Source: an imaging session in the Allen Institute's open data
# In an idle mouse, one free drop of water shifts activity from shallow to deep inhibitory cells in visual cortex

About 24 minutes into this training session, the mouse largely gave up. The gratings kept flashing, but it mostly stopped licking for them. The apparatus had a rule for this: after ten missed trials in a row, it gave a drop of water for free on the next one. That happened 16 times, once during an earlier lapse, and it turned a poor training day into a repeated experiment on what happens in visual cortex when an idle animal is roused.

A typical drop rearranged the inhibitory neurons for more than half a minute. Many cells near the surface became quieter, many deeper cells became more active, and a 4 Hz rhythm driven by the flashes weakened. Mean activity hardly moved. What changed was which inhibitory cells were active. The shallow cells were not simply cells of rest, however, because they surged during the mouse's one run, and again when the screen went blank at the end.

## The circuit and the experiment

Inhibitory neurons in cortex divide their work. Parvalbumin cells mainly inhibit the cell bodies of excitatory neurons. Somatostatin cells inhibit dendrites and other inhibitory cells. VIP cells inhibit somatostatin cells. Layer 1, at the surface, holds further types, including neurogliaform cells, which give slow inhibition to the tips of dendrites.

In this adult male mouse, inhibitory neurons of all types carried the calcium indicator jGCaMP8s. Eight planes of primary visual cortex, each 400 µm across and lying 42 to 311 µm deep, were imaged about 9.5 times a second for an hour. They held 713 cell bodies with usable signal, after likely duplicates between planes were removed. The label does not distinguish types, so every cell identity offered below is a guess. Activity is given as ΔF/F, the percentage by which a cell is brighter than its baseline, and differences are given in percentage points.

The mouse was at an early stage of learning to detect changes. A grating appeared for 250 ms every 750 ms, and licking when it turned by 90 degrees earned water. During the first 24 minutes, the working period, the mouse caught 37 of 63 changes (59%) and licked to 21% of comparable repeats. In the idle period that followed, it caught 13 of 177 (7%). It ran properly only once. No pupil or eye measurements were available, so arousal is inferred from licking, wheel movement and the cortex itself.

## A free drop splits the population by depth

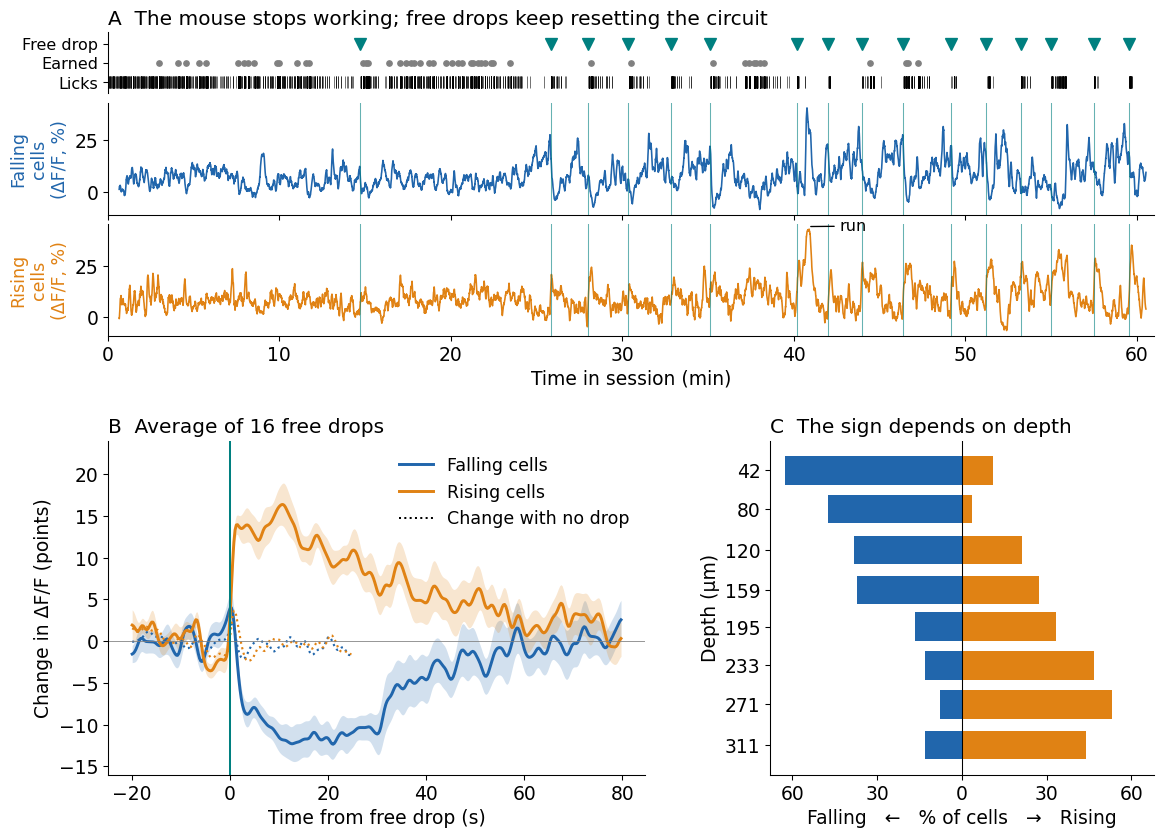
Between 5 and 25 s after a free drop, 196 cells (27%) were reliably less active than before it, and 226 (32%) were more active. I will call them falling and rising cells. Falling cells lost 11 points on average and rising cells gained 13, while the mean of all cells moved by only 1 point. Both groups went their usual way on all 16 drops, even when the drop being tested played no part in choosing the cells.

Depth strongly predicted the sign. At 42 µm, in layer 1, 45 of 72 cells fell and 8 rose. At 271 µm, 9 of 117 fell and 62 rose. The balance tipped between 160 and 200 µm, although both kinds lay side by side in every plane.

The shift took hold within about 3 s and far outlasted the first bout of drinking, which ended after about 4 s. It was half gone at 35 s and mostly gone at a minute. It also overshot the working state: falling cells averaged about 6% ΔF/F during work, 13% just before a drop and under 2% after it.

The mouse stayed restless for about as long. It licked on and off, and its small wheel movements grew from 0.4 to 1.0 cm/s before slowly subsiding. Success at the task was briefer. The mouse caught 5 of 16 changes within 20 s of a drop, but only 1 of 19 in the next 20 s, no better than long afterwards (6 of 117).

Missed changes that brought no water moved each group by less than 1 point. The split remained in moments without licking or wheel movement. It also remained with or without correction for the glow of the surrounding axons and dendrites, the neuropil. Nor was water as such enough. Earned rewards during the working period moved each group by 1 point or less when measured 4 to 10 s later, as did five warm-up drops given free at the start of the session.

The cells therefore seem to report a change of state, which a drop can cause only when the animal has drifted away. Reward is known to recruit VIP cells across the cortex (Szadai et al., 2022), and inhibitory subtypes are known to respond to arousal with opposite signs, in a pattern related to their acetylcholine receptors (Bugeon et al., 2022). A slowly fading wave of such a neuromodulator is a plausible mechanism, though none was measured and arousal cannot be fully separated from the movements that came with it. The surprise is that layer 1, usually regarded as a target of arousing input, mostly went down.

## A deep minority follows the grating, and nearly half the cells answer late

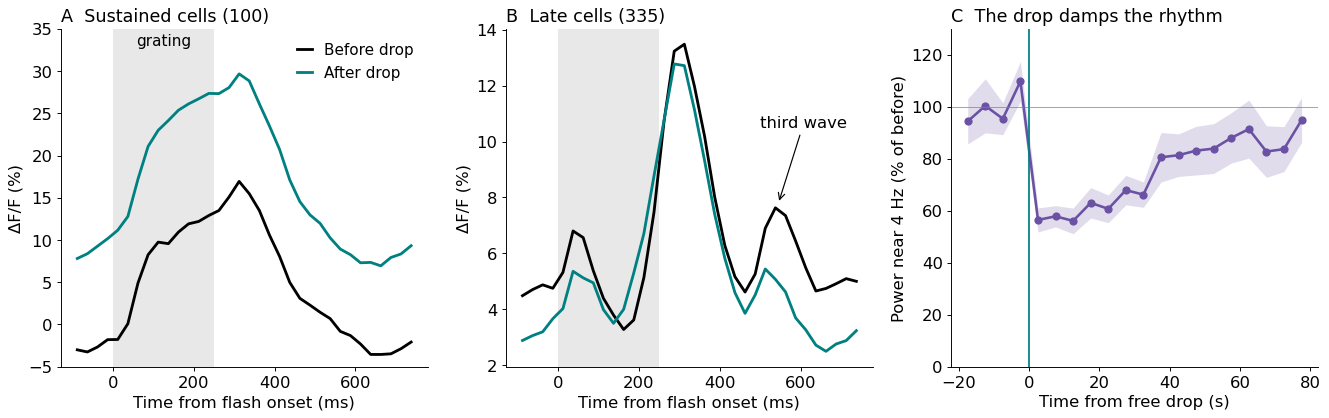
Only 100 cells (14%) rose by more than 3 points in the middle of a repeated flash. These sustained cells climbed within the first 100 ms, stayed up while the grating lasted, and typically gained 10 points. They made up 4% of cells in the top three planes and 25% in the bottom three.

The sustained cells took one side after a free drop: 74 were rising cells and none was a falling cell. The drop mostly lifted their floor. Their activity between flashes rose by 12 points, whereas the response to each flash grew only from 13 to 16 points. The roused cortex thus kept these cells active through the gaps between stimuli.

A much larger group, 335 late cells (47%), gave a small blip at onset, sank back, and then produced a wave of about 7 points that peaked near 300 ms. This wave began at about 200 ms, before the grating vanished, so it cannot be purely a response to its disappearance. The surrounding neuropil carried the same wave, but in 99% of these cells it was larger in the cell body. About a quarter of all cells, at every depth, dipped below baseline in mid-flash. The dip was small, about 2 points, and only half of them showed it before neuropil correction.

Somatostatin cells are known to respond strongly to large gratings (Bugeon et al., 2022), which makes them candidates for the sustained group. My guess is that sustained cells hold other neurons down early in each flash, and that the late wave is a rebound, reinforced when the grating goes off.

## The flashes drive a 4 Hz rhythm that grows when the mouse is idle

Late cells peaked three times in each cycle, at roughly 50, 300 and 540 ms. The first two peaks closely follow events on the screen. The third arrives when the screen has been blank for almost 300 ms. Together they form a 4 Hz rhythm locked to the flashes, at exactly three times their rate.

This rhythm carried 1.7 times as much power during long pauses in licking as during work. A free drop cut its power by about 42%, with a fall on all 16 occasions, and it recovered over the next minute or so. Neighbouring frequencies weakened too, though less, while power at the flash rate itself rose by about 40%. The drop thus reshaped the response to each flash, towards one broad swing in place of three ripples.

Through the idle period, apart from the run, the rhythm in the neuropil waxed and waned with the falling cells (correlation 0.76) and against the rising cells (−0.67). When the flashes ended, the population lost almost nine tenths of its 4 Hz power, as expected if the rhythm needs the stimulus.

Familiar stimuli are known to evoke an oscillation near 5 Hz in mouse visual cortex (Gao et al., 2021). Here the grating appears and disappears 250 ms apart, which would push such an oscillator twice in step with its own period. One reading is that the idle circuit resonates and the roused circuit is better damped. But the third peak could simply be a delayed response to the grating's disappearance. With only one flash timing, the session cannot show whether 4 Hz is the circuit's own frequency.

## Most inhibitory cells surge when the flashes stop

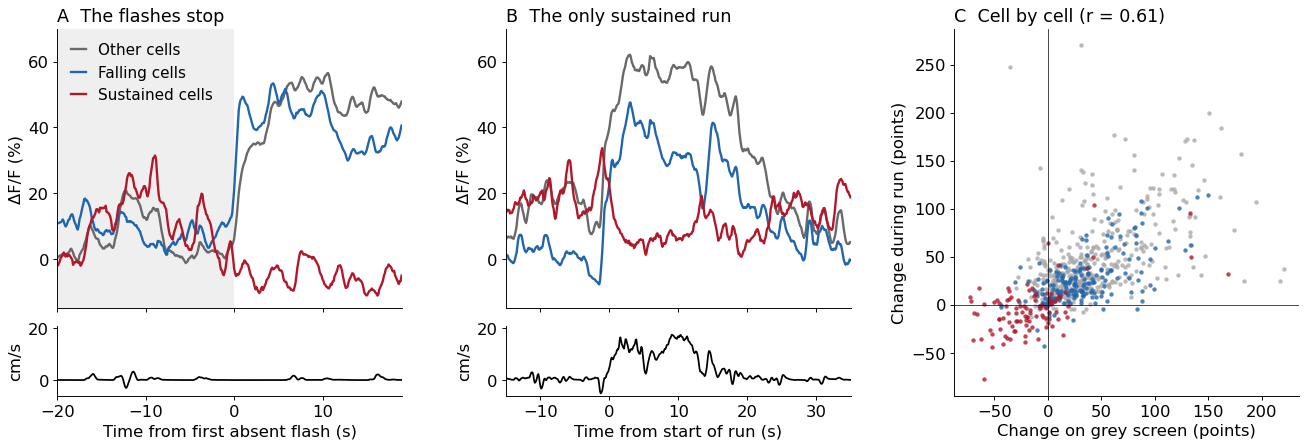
Judged flash by flash, most of these cells look excited by the gratings. The end of the session suggests the opposite. When the flashes stopped and the screen stayed grey, 395 cells (55%) rose beyond their ordinary range of fluctuation, by a median of 45 points. That is about six times the late wave. They were halfway up 0.6 s after the first absent flash was due, and they stayed up for the remaining 19 s. The mouse neither ran nor licked.

In the top three planes, mean activity went from 6% to 49% ΔF/F. Of the 335 late cells, 220 rose, so their response to each flash may have been a ripple on top of a much deeper suppression. Sustained cells were the exception: 5 rose and 39 fell, although most of those falls appear only after neuropil correction.

This happened once, and surprise at the ending could have contributed. The grey screen before the first flash gives a partial check. Of the cells that rose at the end, 90% were also more active then than in the first half minute of flashes. That difference was smaller, a median of 16 points, and the mouse was moving and licking at the time. Among falling cells it was only about 4 points, so their strong response to a blank screen rests on the ending alone.

VIP cells in trained mice are known to be suppressed by familiar images and to ramp up when one is omitted (Garrett et al., 2020). Here a similar rise appeared while the mouse was still training on gratings. It involved too many cells to be plausibly confined to VIP cells, including 61% of those in the shallowest plane. In auditory cortex, somatostatin cells tightly control the sensory responses of layer 1 neurons (Abs et al., 2018). Inhibition from the sustained cells, renewed every 750 ms, could hold these cells down in the same way.

## One run recruits most cells, including those that the drop quiets

In the 41st minute, about half a minute after a free drop, the mouse ran for about 15 s at 11 cm/s. During this run, 461 cells (65%) rose beyond their ordinary range, by a median of 39 points. Only 23 fell, and 21 of those were sustained cells. Their fall depends partly on neuropil correction, so the safer statement is that sustained cells were left out: just 8 of the 100 rose.

Running and the grey screen recruited largely the same cells (correlation across cells 0.61). The pattern during running bore almost no relation to the pattern after a free drop (−0.1 to 0.2, depending on the baseline). Falling cells, which lost 11 points after a drop, joined in with the rest and gained 26 during the run.

A single scale of arousal cannot easily produce this. Falling cells were active when the mouse was idle, quiet when it was roused but only fidgeting, and most active when it ran. In a survey of identified subtypes, alert stillness generally lay between the least aroused state and running (Bugeon et al., 2022). One possibility is that falling cells receive arousing input together with inhibition from sustained cells. The inhibition would win after a drop, and the excitation during a run.

Two observations warn against this tidy account. Running usually strengthens the responses of somatostatin cells to large stimuli (Dipoppa et al., 2018), but the sustained cells' flash response was, if anything, smaller during the run (10 points against 15). The shallow cells also surged 11 other times without running, and sustained cells dipped on only about half of those occasions. A single run may also reflect a startle as much as locomotion.

## The cortex still signals changes that the mouse ignores

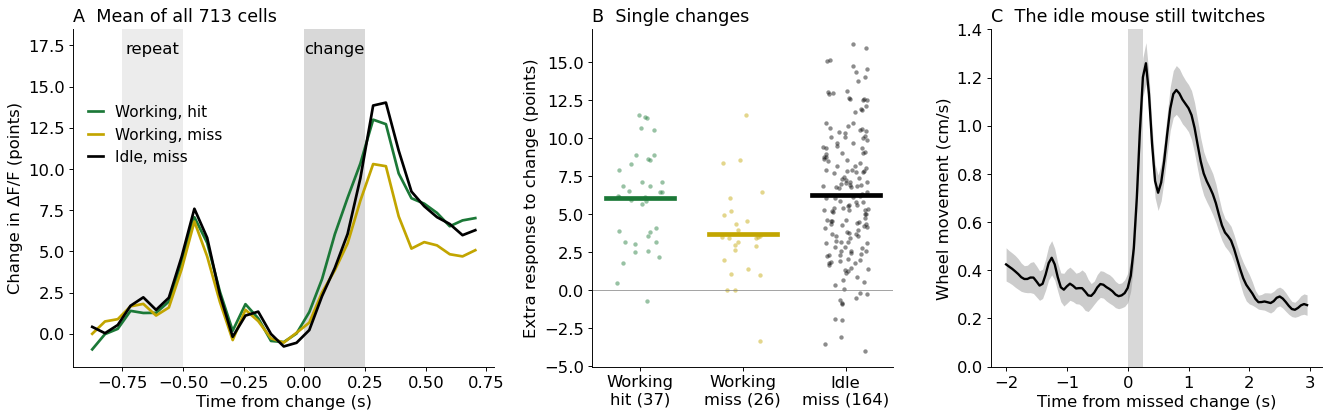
On missed trials, with no reward to confuse matters, 577 cells (81%) responded more to a newly changed grating than to the same grating after many repeats. Only 8 responded less. The mean response was 9.5 points against 3.6. In the top three planes, which barely answered repeats, it was 6.3 against 1.0.

While the mouse was working, this signal was related to success. The extra response to a change was 6.0 points on hits and 3.7 on misses, and the gap remained when trials with early licks were left out. In the idle period, however, missed changes evoked an extra 6.3 points, as much as hits had. The population told those ignored changes from repeats with 95% accuracy on held-out trials.

The body registered them too. After 116 idle misses with no licking nearby, wheel movement nearly tripled, from 0.33 to 0.96 cm/s, with a first peak at 0.3 s. The neural signal grew with this twitch: 4.3 extra points in the half of trials with smaller twitches, against 7.7 in the rest. Movement may add to the signal, or a stronger signal may provoke a larger twitch. Movement cannot be the whole explanation, since 30 trials with no twitch still gave 3.2 extra points.

The probable source of that remainder is adaptation: repetition weakens the inputs tuned to one orientation, and a change engages fresh ones. Misses during work came with almost no twitch, and their smaller signal need not mark a failure to see. The population still flagged 23 of those 26 changes, and 15 were followed within 1.5 s by a lick that came too late. The idle misses, with their full signal and their twitch, point to lost motivation.

## Inhibitory cells distinguish gratings that the task treats alike

The four gratings formed two pairs of the same orientation, 0 and 180 degrees, and 90 and 270 degrees. The members of a pair presumably differed only in where the light and dark stripes fell, and the mouse was never asked to tell them apart. Yet 283 cells (40%), including 71 of the 100 sustained cells, distinguished the members of at least one pair. These preferences held between the two halves of the session (correlations of about 0.7). The population identified which of the four gratings was showing in 256 of 262 held-out runs of repeats.

Orientation preference itself was mild. A typical sustained cell responded about 20% more to one orientation than to the other. Neighbouring cells shared their preference within a pair only weakly (correlations of 0.1 to 0.2), which argues against a common cause such as local brightness being the main one. Each cell probably draws on a slightly uneven sample of excitatory inputs, so that broad pooling does not erase the position of the stripes.

## What the session suggests

In this one mouse, the inhibitory population had at least two nearly independent ways of changing. A free drop traded activity between shallow and deep cells and weakened the 4 Hz rhythm. During the run and after the flashes ended, most cells rose far above their usual level and left the sustained cells behind. The first pattern rests on 16 repetitions, the second mainly on two brief episodes.

The small, deep group of sustained cells stood apart in both, and my guess is that it restrains many of the others. If so, silencing those cells during the flashes should release the shallow cells much as the grey screen seemed to, and should weaken their fall after a free drop.

